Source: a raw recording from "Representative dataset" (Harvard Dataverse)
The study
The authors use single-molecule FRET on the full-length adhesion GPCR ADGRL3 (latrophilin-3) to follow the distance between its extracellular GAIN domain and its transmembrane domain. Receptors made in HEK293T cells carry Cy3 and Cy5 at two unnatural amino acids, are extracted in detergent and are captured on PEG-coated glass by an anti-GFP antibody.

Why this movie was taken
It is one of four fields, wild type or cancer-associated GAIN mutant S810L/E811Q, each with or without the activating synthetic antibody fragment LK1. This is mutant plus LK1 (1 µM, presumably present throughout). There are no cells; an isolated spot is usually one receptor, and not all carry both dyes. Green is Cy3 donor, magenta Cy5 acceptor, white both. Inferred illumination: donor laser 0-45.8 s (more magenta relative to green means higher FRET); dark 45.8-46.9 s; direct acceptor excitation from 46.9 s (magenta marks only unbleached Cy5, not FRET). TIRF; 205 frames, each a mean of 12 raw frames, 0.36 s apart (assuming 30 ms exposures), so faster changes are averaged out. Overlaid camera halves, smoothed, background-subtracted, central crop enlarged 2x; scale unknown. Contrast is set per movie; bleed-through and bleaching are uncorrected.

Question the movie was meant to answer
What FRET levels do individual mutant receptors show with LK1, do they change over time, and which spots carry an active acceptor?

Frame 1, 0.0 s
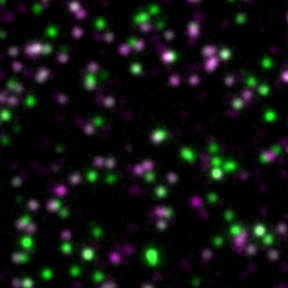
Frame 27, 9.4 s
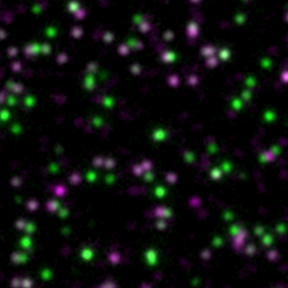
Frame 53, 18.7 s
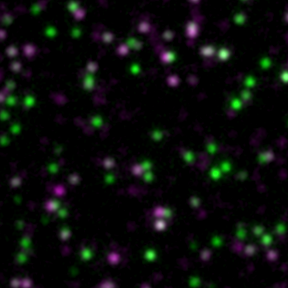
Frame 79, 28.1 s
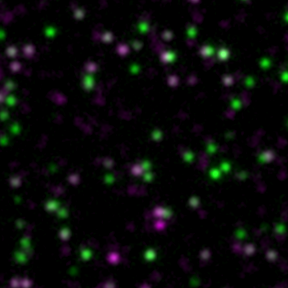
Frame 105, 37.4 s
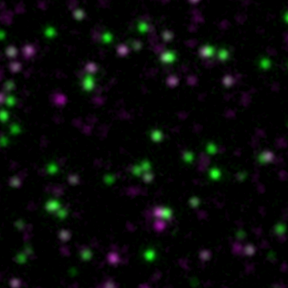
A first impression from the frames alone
Receptors that jump to high energy transfer go dark within seconds, although high transfer should protect Cy3. Two isolated receptors share an order of events. One moves from Cy3-dominant (1.8 s) through shared (4.0 s) to Cy5-dominant (6.1-8.3 s) and is gone at 9.4 s. The other shares emission at 29.1 s, is bright and Cy5-dominant at 31.3 s, and is gone at 33.5 s. Transfer shortens the time Cy3 spends excited, so donor bleaching should normally become less likely in the close state; prompt loss after the jump is therefore mildly unexpected. A faint direct-excitation Cy5 seems to remain at the first site until about 50 s, which suggests its Cy3 failed and the receptor did not detach. Speculative explanations are a dye-dye contact state at very short distance that quenches or damages Cy3, or an altered Cy3 whose spectrum shifts into the Cy5 channel shortly before it dies. Two cases could be coincidence.

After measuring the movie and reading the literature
Two receptors bleach after FRET jumps: probably coincidence
Two single receptors really do switch to high energy transfer and lose signal within seconds, but they fail in different ways, and in four movies only 2 of 14 receptors followed after such a switch went fully dark within 6 s (0.9 expected), so ordinary dye bleaching is the likeliest explanation, though the sample is too small to rule out a modest link.

Each receptor carries Cy3 and Cy5 on its extracellular GAIN and transmembrane domains, so green turning magenta normally means that the domains approach. The reader saw two receptors do this and then vanish. What would settle a causal link, more fields and Cy3-only receptors, does not exist here, so cause is untested.

The sequences are real. The first spot is Cy3 only for 3 s, switches abruptly with nearly conserved total light, and disappears 5.4 s later. Direct excitation then shows a Cy5 at the site that bleaches in one step at 51.5 s. The receptor stayed and Cy5 worked, so Cy3 bleached or stayed dark. The Cy3-only start cannot be told from a dark Cy5, so the jump may be Cy5 waking up.

The second receptor, after 22 s of steady transfer, fluctuates, jumps to almost complete transfer for 1.4 s and loses Cy5. It does not go dark: a weak Cy3 remains for about 10 s. One case spares Cy5, the other loses it.

I segmented 409 spots in four fields. Nineteen jumps in 16 receptors reached transfer of 0.6. Two ended directly in darkness, both the reader's, against 0.93 expected (p = 0.26). Of 51 losses, two followed a rise in transfer, against 1.3 expected (p = 0.38). Darkening falls about two-fold with transfer over all movies, though not in wild type plus LK1, in line with published FRET-enhanced photostability (PMC6023872).

A stricter recount, one jump per receptor and any later loss, goes partly against coincidence. Fully dark within 6 s: 2 of 14, 0.93 expected. But any dye lost within 10 s: 6 of 14, 2.9 expected (p = 0.05), and in the main movie 3 of 5 lost a dye within 6 s, 0.59 expected (p = 0.014), including a receptor the reader did not name. The two trigger cases are in every count, and several windows were tried. Sister fields alone show no clear excess (1 of 9 within 6 s, 1.0 expected). Dim donors after Cy5 loss occur in 4 of 19 cases here and 0 of 38 elsewhere, unexplained.

Averaging 12 raw frames hides events under 0.36 s, so the dim Cy3 could be averaged blinking and a brief intermediate at either loss would be missed. Smoothing, background subtraction and clipping at zero affect exact E. They do not produce the steps, which last 4-15 frames. Choosing two cases from sparse stills favours coincidences.

The paper could not be reached. Routine bleaching and blinking is my reading, about 70%; a modest link between fluctuating dyes and early bleaching is open.

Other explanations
1. Fluctuating receptors or dyes are more prone to bleach (shared cause, such as dye environment or oxidation), without the jump causing loss. For: any-dye loss within 10 s 6 of 14 against 2.9 expected. Against: p = 0.05 with the trigger cases included; sisters 3 of 9 against 1.9. About 15%.
2. Dye-contact or very-short-distance state that quenches or damages dyes, site 2. For: green near zero at E 0.99, loss 1.4 s later, Cy3 then dim (17%; other acceptor losses leave a median 84-99%). Dim donors follow 4 of 19 acceptor losses in the main movie and 0 of 38 in the sisters, which ordinary bleaching does not explain by itself. Against: total does not dip in the high state; one molecule. About 8%.
3. Effect special to mutant plus LK1 (short-lived compact state). The main-movie excess and the 4 of 19 dim donors fit, but a single field cannot separate biology from buffer or laser differences. About 4%.
4. Red-shifted Cy3 before death. Site 1: a separately excitable Cy5 is present 38 s later; under 2%. Site 2: had been a steady FRET pair for 22 s; about 2%, not directly tested.
5. Detachment: site 1 excluded by the remaining Cy5; site 2 disfavoured by green at the same place until about 42 s. Under 2%.
6. Overlap or drift: disfavoured (neighbour 17 px, centroids agree).

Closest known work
Nearest opened: PMC4027219, Cy3/Cy5 on DNA: reversible and irreversible loss of FRET, with a warning that dye bleaching imitates conformational change. Same dyes and same caution; it studies downward conversions, not survival after upward jumps. PMC6023872 (opened passages): FRET competes with donor bleaching and lengthens donor on-time about 1.5 to 2.3-fold at E about 0.3-0.5. Same: average protection of similar size; differs: other dyes, no jump-then-loss test. PMC9916991 (abstract opening only): red-shifted photo-isomerised Cy5, not Cy3. PMC10514447 (abstract only): single-molecule FRET of the glucagon receptor extracellular domain. What is left as new: only the unproved, post hoc hint that dye loss follows upward jumps more often in this one field.

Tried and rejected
Loss straight after jumps at seven threshold settings: pooled p 0.037-0.63, only the strictest (6 jumps) below 0.05; main movie p 0.004-0.20; sisters 0 losses, 0.2-2.2 expected; looser settings count some receptors twice. A first count that ended an episode at any downward step hid later losses in (62,58), (32,205) and WT+LK1 (49,94); recounted irrespective of later steps in a check. Null points there are repeated samples of the same receptors (main 29, WT 16, mutant 47, WT+LK1 12 receptors), and the simulation ignores this, so p values are optimistic. Rise in E before loss: no enrichment. Strict search for Cy5 dark-state recoveries: 1 found, in mutant without LK1; it missed site 1, whose high state is split into short segments. Brightness was scaled per movie to an estimated single-dye level; leak 12% and gamma 1 assumed.

